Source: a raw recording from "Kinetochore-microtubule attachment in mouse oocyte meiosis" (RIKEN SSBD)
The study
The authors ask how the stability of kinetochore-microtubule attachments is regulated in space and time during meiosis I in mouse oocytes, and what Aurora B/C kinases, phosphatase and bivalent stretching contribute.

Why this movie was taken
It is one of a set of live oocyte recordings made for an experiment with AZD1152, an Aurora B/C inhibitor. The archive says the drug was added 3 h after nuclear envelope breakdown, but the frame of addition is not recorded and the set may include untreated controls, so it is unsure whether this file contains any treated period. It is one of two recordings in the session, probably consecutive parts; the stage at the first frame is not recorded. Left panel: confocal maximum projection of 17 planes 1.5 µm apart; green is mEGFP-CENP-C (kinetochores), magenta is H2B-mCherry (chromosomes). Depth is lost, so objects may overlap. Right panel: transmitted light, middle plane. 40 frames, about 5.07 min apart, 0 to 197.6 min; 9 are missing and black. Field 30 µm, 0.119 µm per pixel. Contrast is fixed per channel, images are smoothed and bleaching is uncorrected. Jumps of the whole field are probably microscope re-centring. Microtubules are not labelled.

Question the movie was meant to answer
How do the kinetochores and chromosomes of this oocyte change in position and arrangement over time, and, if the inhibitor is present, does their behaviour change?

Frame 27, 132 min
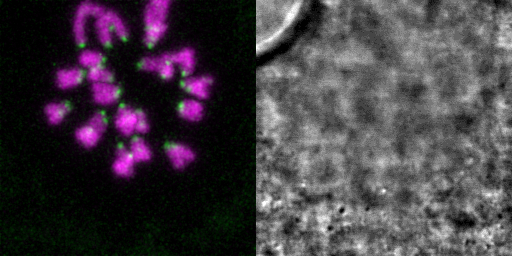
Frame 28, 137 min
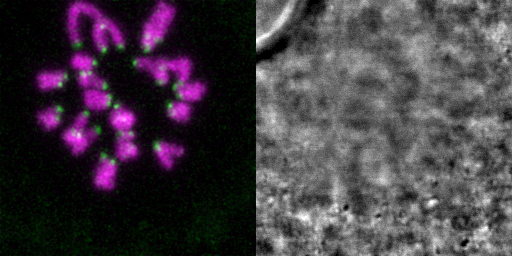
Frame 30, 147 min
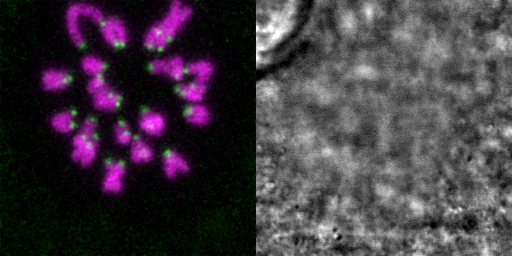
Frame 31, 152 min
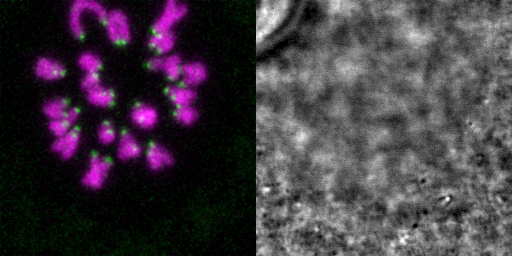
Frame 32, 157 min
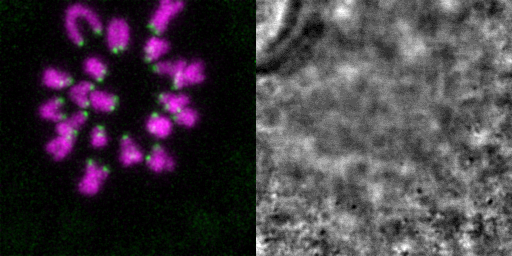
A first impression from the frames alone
A V-shaped bivalent becomes a compact oval within about 10 min, possibly by turning its kinetochore axis into the depth direction. At 137 min the bivalent beside the arch is a dim V with separated, inward-facing CENP-C tips. By 147 min it is a brighter, thicker oval with two foci about 0.6 µm apart at its inner tip, and it keeps this form at 152-157 min. The gain in H2B brightness as it narrows suggests that the two arms now overlap in depth, so it may have rotated rather than only closed. If the ring is seen nearly along the future spindle axis, the homologous kinetochores would have turned from lying side by side around the ring to lying along that axis. That would be a possible step toward bi-orientation that the projection makes look like loss of separation. The frames show the shape and brightness change; the rotation and its meaning are inference. The V and the arch overlapped at 137 min, so the starting assignment of foci is uncertain.

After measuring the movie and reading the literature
A V-shaped chromosome pair closes, then partly reopens
In one mouse egg precursor, about an hour and a half after its nucleus broke down, a V-shaped pair of matched chromosomes changes until its tips almost touch and then spreads part of the way again; its arms still look side by side at first, so simply turning edge-on does not fit, although depth was not measured.

The test that would decide this finding, the 3D distance between the two kinetochore foci, cannot be run: depth is lost in the projection. What follows concerns one bivalent in one oocyte.

The nucleus disappears between about 46 and 61 min, so the event at 137-157 min lies roughly 75-110 min after breakdown, in early prometaphase I. The stated drug addition would fall after this file ends.

The shape change is real. The V is followed frame to frame from 86 min. Its foci are ambiguous against the arch at 106-122 min but clear by 137 min. The tips are 1.96 µm apart at 137 min, 1.11 at 142, 0.57 at 147 and 0.58 at 152. The H2B gain is local to it. The form does not last: the tips part to 1.10 µm at 162 min and 1.47 at 177.

A rigid turn alone does not fit the two usable closed frames, 147 and 152 min. The tips shrink to 0.29 by 147 min but the mid-arms only to 0.67 (2.02 to 1.36 µm), with non-overlapping ranges. A simulated rigid turn that brings the tips to 0.58 µm leaves mid-arms 0.77 µm apart, no gap, and a width of 1.47 µm; the movie shows 1.36 µm, a 28% gap and about 2.4 µm. The tips therefore probably converged, about 75% likely.

Several results count against closing as the whole story. In simulation it gives almost no brightening, yet the bivalent brightened from 0.59 to 0.76. A 45 degree turn alone would explain the mid-arms, though not the tips. An earlier simulation left a gap even at 70 degrees, so the gap alone decides nothing. On a single arm the two-ridge fit invents separations of 0.6-1.7 µm without a gap, so later frames are uninformative. A V twisted in depth could shrink unevenly when turned.

In a second oocyte, AZD_1_L6, one bivalent goes from 2.34 to 0.69 µm and back to 1.73 µm. Its mid-arms shrink about as much as its tips and the gap vanishes, which a rigid turn would give. Approach and reopening thus occur in 2 of 2 bivalents measured; unequal shrinkage in 1 of 2.

No microtubules are labelled, so cause and attachment are untested, and a step toward bi-orientation is unsupported. The nearest opened paper reports bivalent rotation in mouse prometaphase; 3D homologue tracking is established. The source paper could not be opened. This is an ordinary movement of a known kind, and a warning against reading brightness in a maximum projection as depth overlap.

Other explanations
1. Rigid turn of the kinetochore axis into depth, with no shape change: about 0.12. For: local brightening, short tips, the L6 case. Against: unequal shrinkage, gap and two-arm width at 147-152 min. It survives mainly if the V was twisted in depth.
2. Tip convergence combined with a large partial turn (about 45 degrees): about 0.25, inside the 0.75 above. For: mid-arm change and brightening. Against: a closed shape turned 45 degrees loses its gap and narrows to 1.6 µm in simulation.
3. Tilting of the whole body, apex into depth: about 0.08 as the main cause; likely contributes at 172 min, when the shape is single-peaked and brightest. It would not by itself shorten the tip distance.
4. Different bivalents or borrowed foci: about 0.02. Continuous frames, an intermediate at 142 min, and the arch keeps two foci.
5. Display, bleaching or focus: about 0.01. Field and arch do not change in step.
6. The two foci are sisters of one homologue: about 0.02. Similar brightness to earlier single foci, no third focus, continuous approach.
7. Drug effect: very unlikely. The nucleus breaks down at about 46-61 min, so addition 3 h later falls after the file ends.

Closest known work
Nearest opened: PMC6063951 (passages read): mouse bivalents rotate relative to the spindle 2-6 h after nuclear breakdown, and it cites earlier work for frequent reorientations. Same kind of movement; differs in following a hybrid driving bivalent, later, with a cortex-centre readout.
PMC4507009 (passages read): same laboratory, CENP-C and H2B markers, 1.5 µm planes; tracks kinetochores in 3D and plots inter-homologue distance and axis angle, around metaphase and in ageing. The measurement that would settle this case; no V-closing in the passages read.
PMC12457643 (passages read): chromosomes moving over the spherical spindle to the prometaphase belt, citing Kitajima 2011. Same stage; no single-bivalent closing in the passages read.
PMC4755749 (passages read): rotated bivalents in human oocytes from split sister kinetochores; different, metaphase.
PMC7253481 (passages read): context only.
Kitajima 2011 (Cell) is probably the closest, but was not opened.
Left as new: only the unequal approach of tips and mid-arms in one early bivalent, in projection.

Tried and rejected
Brightness alone as a sign of depth overlap: rejected, since a maximum projection does not add planes, brightness rose before the arms met, and it fell back by 157 min. Dip alone as proof of in-plane arms: rejected, since one simulation gave a dip at 70 degrees. Fitted separations without a dip (157 min on, and late L6 frames): rejected after the one-arm control. L6 as a repeat of non-rigid closing: rejected; only tip approach and reopening repeat. Apex-to-tip length: scatters from 2.9 to 3.7 µm because the arch touches the apex. Half-maximum widths of the open V fail in the gap and were not used. Tip distances before 127 min are not relied on. Only one other bivalent was measured, chosen by eye, so no frequency is claimed.

